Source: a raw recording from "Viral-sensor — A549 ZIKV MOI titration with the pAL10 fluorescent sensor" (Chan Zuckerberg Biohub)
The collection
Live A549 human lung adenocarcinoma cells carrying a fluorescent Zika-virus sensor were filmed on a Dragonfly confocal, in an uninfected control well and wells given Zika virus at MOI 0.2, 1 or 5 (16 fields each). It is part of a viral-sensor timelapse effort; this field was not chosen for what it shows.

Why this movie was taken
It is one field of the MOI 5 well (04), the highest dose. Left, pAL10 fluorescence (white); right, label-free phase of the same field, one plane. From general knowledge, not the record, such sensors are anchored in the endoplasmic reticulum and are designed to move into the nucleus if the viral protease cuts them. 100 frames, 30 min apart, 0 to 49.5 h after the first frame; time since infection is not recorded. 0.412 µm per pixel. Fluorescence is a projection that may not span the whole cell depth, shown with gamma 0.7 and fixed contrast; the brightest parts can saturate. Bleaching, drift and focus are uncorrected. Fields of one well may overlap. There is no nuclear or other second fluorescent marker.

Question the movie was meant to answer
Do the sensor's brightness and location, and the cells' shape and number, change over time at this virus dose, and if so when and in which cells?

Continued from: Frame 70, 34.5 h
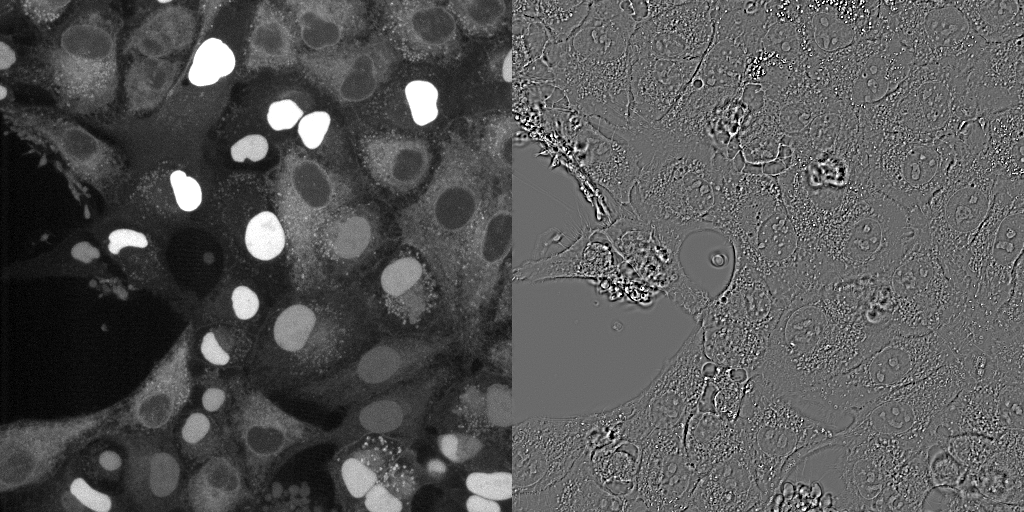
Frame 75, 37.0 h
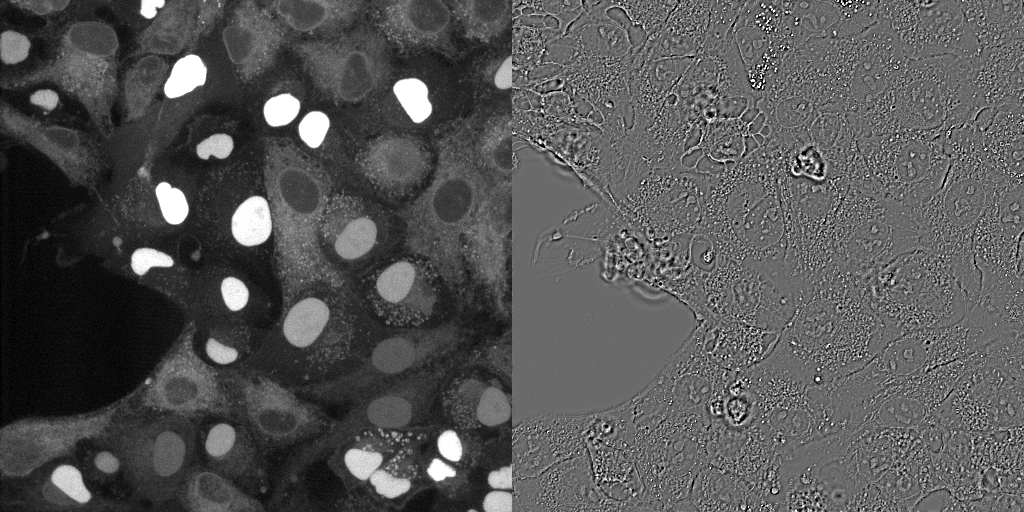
Death and vacuolation now reach more sensor-released cells, while survivors keep the sheet closed. At the gap's edge, the cell with the dimmer filled nucleus stays spread, its process reaching into the free space, until 36 h. By 36.5 h it has contracted and lost most of its nuclear signal, and by 37 h blebs and thin remnants are left. That speed resembles apoptosis, and its much brighter neighbour survives, so sensor brightness does not predict which cell dies first.

Honeycomb compartments enlarge around the notched nucleus in the upper sheet and another bright nucleus at the left border. Both resemble the earlier vacuolated cell before its slower death, but neither has collapsed.

Neighbours close the round hole beside the dying cell by about 36 h, enclosing small remnants. Low on the right, the two new daughters of the slow mitosis become compact, very bright nuclei by 35 h, completing sensor re-import within about half an hour of division. Release also continues: a right-hand nucleus, dark at 34.5 h, approaches parity by 36.5 h, probably early cleavage.

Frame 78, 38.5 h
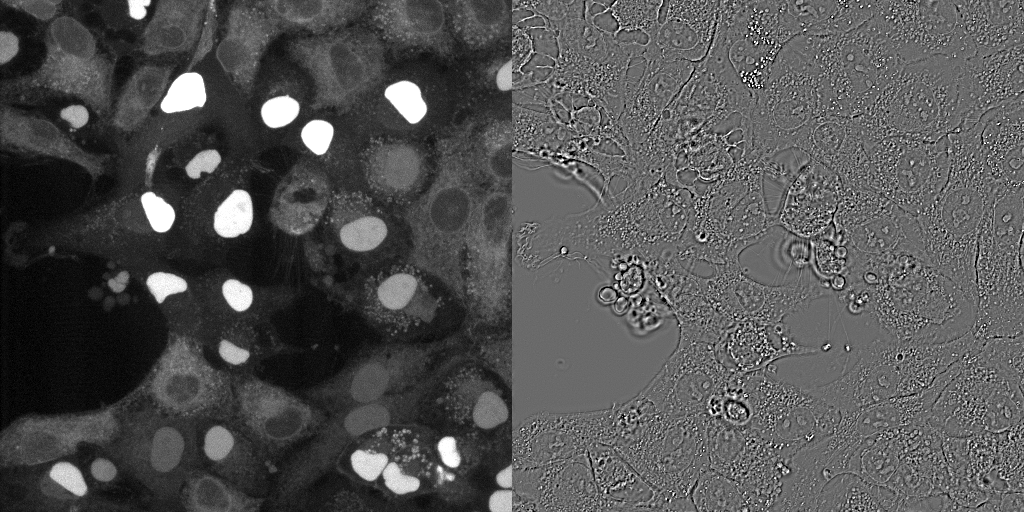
One death and one probable mitosis now open a hole inside the sheet. The central island cell, whose nucleus filled at about 30 h and kept a smooth outline, stays spread through 37.5 h, then loses that signal within one 30-minute frame, leaving blebs by 38 h. This abrupt course again resembles apoptosis, about 8 h after visible release, and it came without the notching or vacuoles seen before some other deaths, so those changes are not a required prelude.

Its sensor-uncut neighbour stretches a pointed process toward the space at 38 h while its nuclear rim breaks down and the interior turns uneven. By 38.5 h it has rounded on retraction fibres around an irregular, sensor-free patch, probably condensed chromosomes, so mitosis fits better than damage. Its rounding widens the hole, which neighbours have not yet closed.

At the free edge, a cell with a very bright nucleus spreads a broad protrusion into the open space despite the blebbing corpse beside it. The notched nucleus and its vacuolated cell persist. The right-hand nucleus near parity now exceeds its cytoplasm, supporting continued cleavage.

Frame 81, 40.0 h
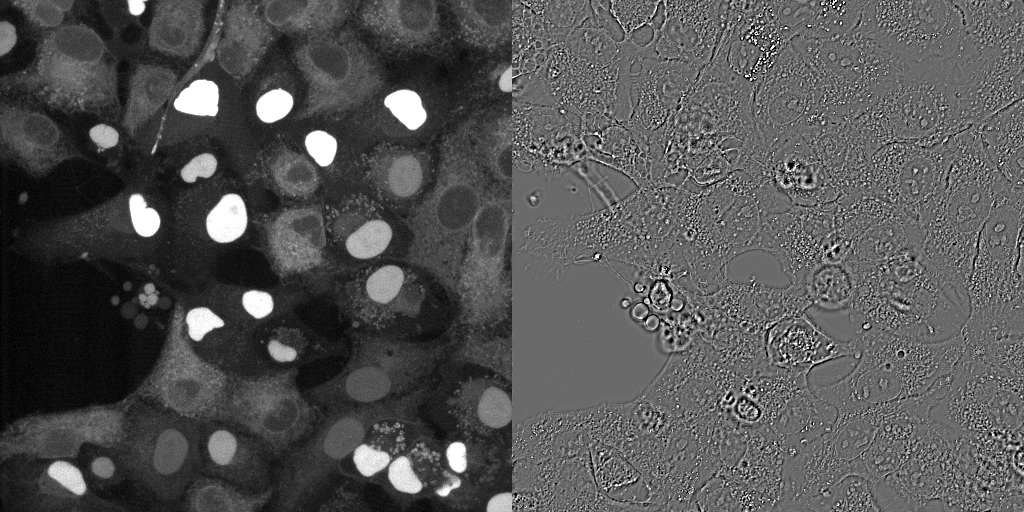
The rounded uncut cell completes mitosis, confirming that its earlier shape change was not damage. It has split by 39 h, and by 39.5 h both daughters have re-formed dark nuclei bordered by ER signal, so there is no sign of released sensor for their nuclei to import. Both are respreading by 40 h. The lower daughter broadens back toward the hole while adjacent cells also advance, leaving it divided into smaller openings; cell spreading rather than cell number alone does the repair. The corpse there condenses from blebs into one round body by 39.5 h, repeating the earlier uncleared-corpse pattern.

Sensor-released cells stay motile. Below the hole, a granule-rich cell advances with its indented nucleus, but its outline draws in around crowded granules by 40 h, which could be traction or the start of contraction toward death. At the free edge, a very bright nucleus becomes deeply notched by 39.5 to 40 h; crowding seems less likely beside open space, so migration forces or a perinuclear compartment are possible. The older notched nucleus persists.

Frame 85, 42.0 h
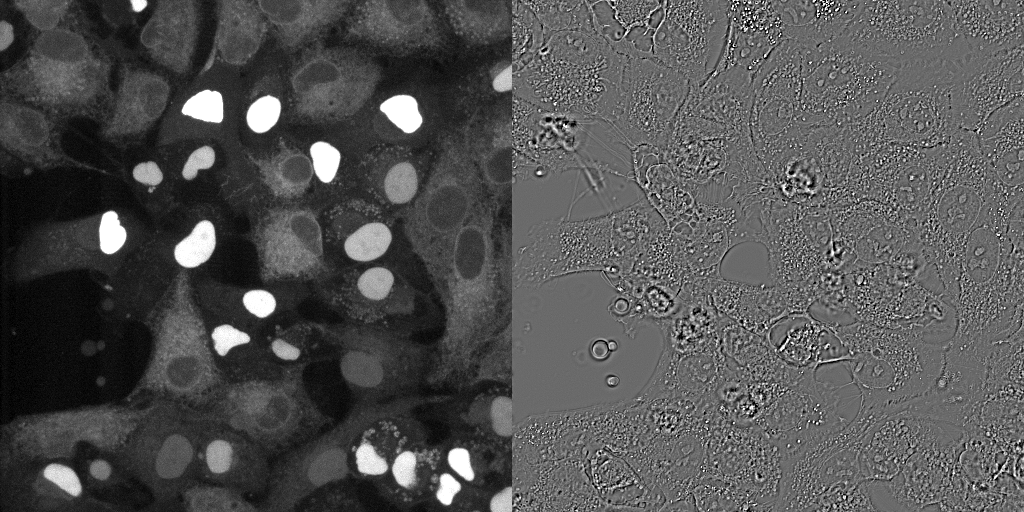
The cells mainly redistribute traction over these two hours, with no new death, while one late release matures. The right-hand nucleus that began to fill at about 36.5 h keeps brightening, to roughly four times its outer cytoplasm by 42 h, as its ER fades to puncta, so cleavage there is now unmistakable. The free-edge cell with the very bright, notched nucleus carries it farther into the open space, so release still leaves the motility machinery working. A sheet cell with a dimmer filled nucleus moves the other way, drawing its margin inward until thin strands span the gap. Large clear compartments crowd around its nucleus, which becomes two-lobed with small sensor-positive buds, possibly from compression or early fragmentation.

Uncut cells remodel too. One beside the gap extends a long, tapered process up to the sheet by 41.5 h, while another withdraws its beaded tail, mostly by 40.5 h. The two recent daughters keep ER-rimmed nuclei no brighter than their cytoplasm, so still no clear release.

Repair inside the sheet is uneven: one opening nearly closes, but the other becomes rounder and wider, probably under tension from its neighbours. The granule-rich cell stays drawn in yet attached, favouring traction over rapid death, although its nucleus shrinks.

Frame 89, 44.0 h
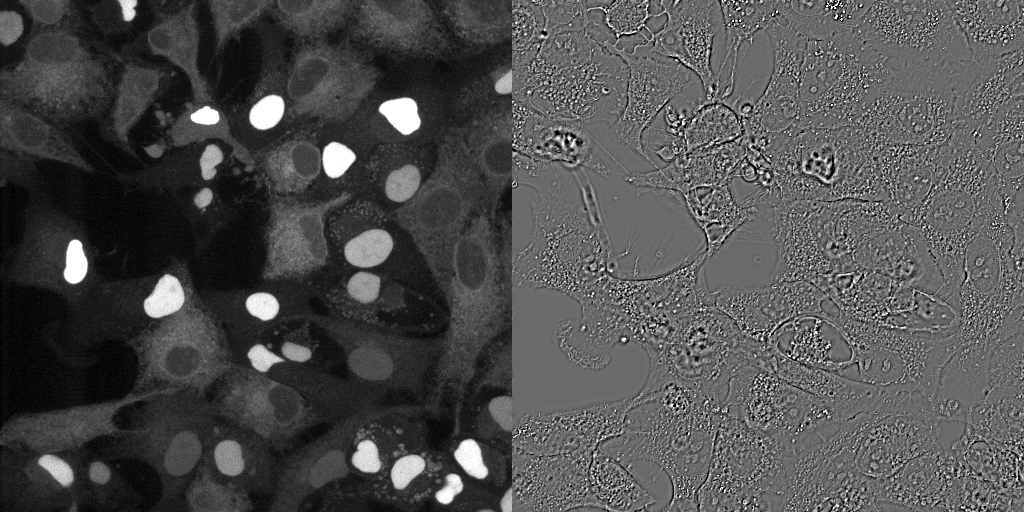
A strongly sensor-released cell in the upper sheet begins to die, this time exposing an intermediate step. Its very bright, wedge-shaped nucleus is steady through 43 h; by 43.5 h the nucleus is smaller and jagged, the cytoplasm has brightened sharply, and the cell has contracted, leaving a stretched process. By 44 h blebs and sensor-bright fragments appear. This resembles apoptosis in which the nuclear barrier fails first, releasing soluble sensor while the plasma membrane still holds it, although contraction also concentrates the cytoplasmic signal. A jagged, persisting nucleus with blebbing argues against mitosis.

The sheet loses tension-bearing contacts there, so the spaces widen around thin bridges. The neighbour with the two-lobed, budded nucleus draws inward beside the older vacuolated cell, and its nuclear profile about halves by 43.5 to 44 h with clear compartments packed around it, so compression and early degeneration are both possible.

The free-edge cell keeps migrating, and its notched nucleus smooths into an elongated shape, so that indentation was reversible and probably mechanical. No new nuclear filling is clear.

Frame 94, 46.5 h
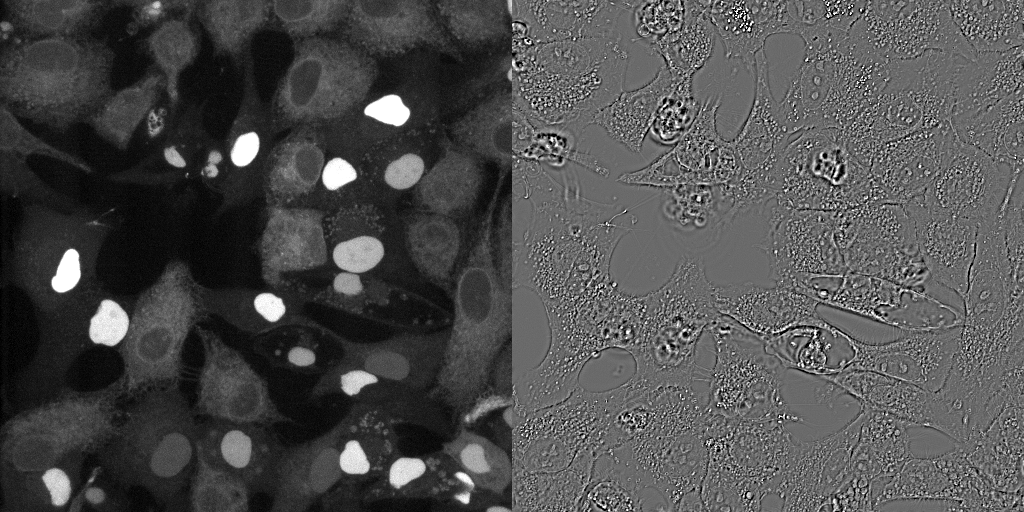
Nuclear failure and contraction now finish the upper-sheet cell's death. Its jagged nucleus is still bright at 44.5 h inside a contracting, sensor-rich cytoplasm, but by 45 h that signal is lost and the cell is a compact round body. At 45.5 to 46 h the corpse still holds sensor in a spongy mesh around dark holes, so sensor escaped the nucleus but not all of it left the cell. A second cell, low on the right, repeats the first step: its ragged, very bright nucleus dims at 46 h as its cytoplasm brightens, while the cell stays attached. At the sheet's upper border, another very bright nucleus loses its signal by 44.5 h and a dense body appears there, probably another death.

The drawn-in cell and its vacuolated neighbour take a mixed course. The lower nucleus thins to faint slivers at 44.5 to 45.5 h, then re-forms a full body by 46 h, while the upper one shrinks to a small round body at 46 h. With large clear compartments around both and the cells still spread, reversible compression or displacement out of the imaged depth fits better than fragmentation. The last strand across the gap breaks by 45.5 h, and the space remains open.

On the right, an uncut cell rounds around a sensor-free patch at 45.5 h, divides by 46 h and respreads, so proliferation still offsets loss. A bright island nucleus flattens and then broadens as its cell moves past the vacuolated one, consistent with reversible squeezing.

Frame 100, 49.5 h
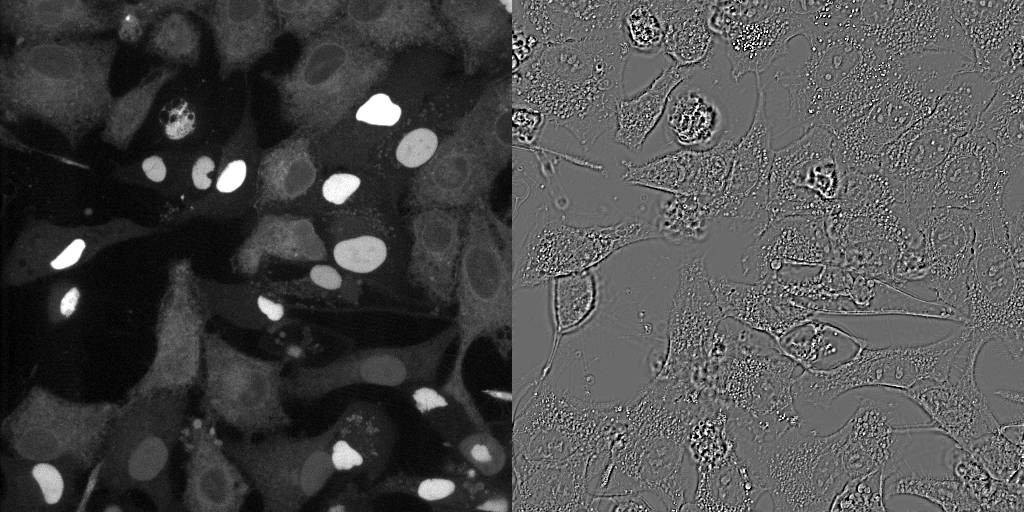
Death continues to remove sensor-released cells right to the end, by more than one route. Low in the island, one bright nucleus vanishes within a single frame and a bleb cluster stands there by 47 h, resembling apoptosis. The very bright cell beside the gap holds a smooth nucleus until 48.5 h. At 49 h its nucleus dims and turns jagged while its cytoplasm brightens; by 49.5 h it is a contracted, smooth-edged body whose small nucleus is bright again but whose cytoplasm has little signal. This repeats nuclear leakage before probable plasma-membrane failure, with no obvious blebs. The right-hand cell that leaked at 46 h is slower: its nucleus keeps shrinking, yet its cytoplasm still holds sensor 3.5 h later, so nuclear leakage need not bring immediate membrane failure. The vacuolated island cell instead fades over about three hours, probably another slow death.

The retracting cell opens a wide gap, and an uncut neighbour narrows along it. The two compressed upper-sheet nuclei regain size, one still curled around a compartment, so their deformation was largely reversible. The upper-sheet corpse keeps a bright, spongy sensor mesh, as if part of its sensor is trapped.

Uncut cells persist to the last frame, so sensor release and death stay asynchronous.

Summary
These A549 cells begin with pAL10 mostly on the ER and nuclear envelope, so most nuclei are darker than their cytoplasm. NS2B-NS3 cleavage is expected to free its fluorescent part for nuclear import. Convincing filling starts at about 9 to 12 h near the lower island's tip, then spreads cell by cell through 22 h as the ER mesh dims, often to puncta. Sharply filled nuclei rise from none detected at 12 h to about 13 at 16 h and 24 at 20 to 22 h; further filling is slower and roughly balanced by death, leaving about 17 at 49.5 h. Meanwhile the cells migrate, divide and join into a sheet.

One margin cell dies at 13.5 h without strong filling. The first death followed from a filled nucleus comes at 21.5 to 22 h, and deaths recur until 49.5 h. Some cells bleb abruptly, as in apoptosis; others vacuolate and fail slowly; three show nuclear leakage into the cytoplasm. Some nuclei are squeezed by compartments inside the cell, and several recover. Loss opens gaps that spreading neighbours close only partly. Released and uncut cells both divide, and uncut cells remain at the end, so infection, cleavage and death are probably asynchronous.

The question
The movie answers most of it. Sensor location clearly changes in many cells: nuclei are mostly dark at 0 h, many outshine their cytoplasm by 22 h, and others fill around 30 and 37 to 42 h, while some stay dark through 49.5 h. Nuclear brightness rises as ER signal falls, but saturation prevents measuring total sensor change. Shape changes include vacuoles, blebs and retraction, seen at 13.5, 22, 30, 40 and 49.5 h. Cell number rises early through migration and division, then deaths offset division; I have no count, and cells cross the field's borders. A second MOI 5 field behaves alike, reaching about 30 filled nuclei, whereas three uninfected fields show only scattered, passing detections. Virus dependence is therefore well supported. One MOI 1 field has no lasting filled nucleus until about 24 to 26 h and never more than about five, which suggests a dose effect, but it is a single, sparser field.

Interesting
First, sensor-released cells divide, and daughter nuclei re-concentrate the sensor (24 to 26 h, 30.5 to 32 h, 32 to 35 h). Protease activity may not impose a prompt cell-cycle block. Two sisters born at 11 h also fill within about an hour of each other, yet one dies at 22 h and the other is still attached at 49.5 h. I am confident of the divisions and lineage, but not of each cell's infection. Staining for viral envelope protein or RNA after live imaging, with lineage tracking and a sensor lacking the cleavage site, would test this.

Second, nuclear signal leaks into the cytoplasm in three cells (43.5, 46 and 49 h), one of which keeps its leaked sensor for at least 3.5 h, whereas others bleb abruptly or vacuolate first. This could mean several death pathways, or one sampled at different stages. I am moderately sure of the order, less of the mechanisms. Faster imaging with nuclear-envelope, caspase, ER and membrane-permeability reporters, plus caspase inhibition, would separate them.

Third, some cells keep dark nuclei to 49.5 h beside released ones. They may have escaped infection or resisted it, perhaps through interferon, or cleave too little sensor to detect. The persistence is clear; the cause is a guess. Viral RNA staining, an interferon reporter and JAK inhibition would help.

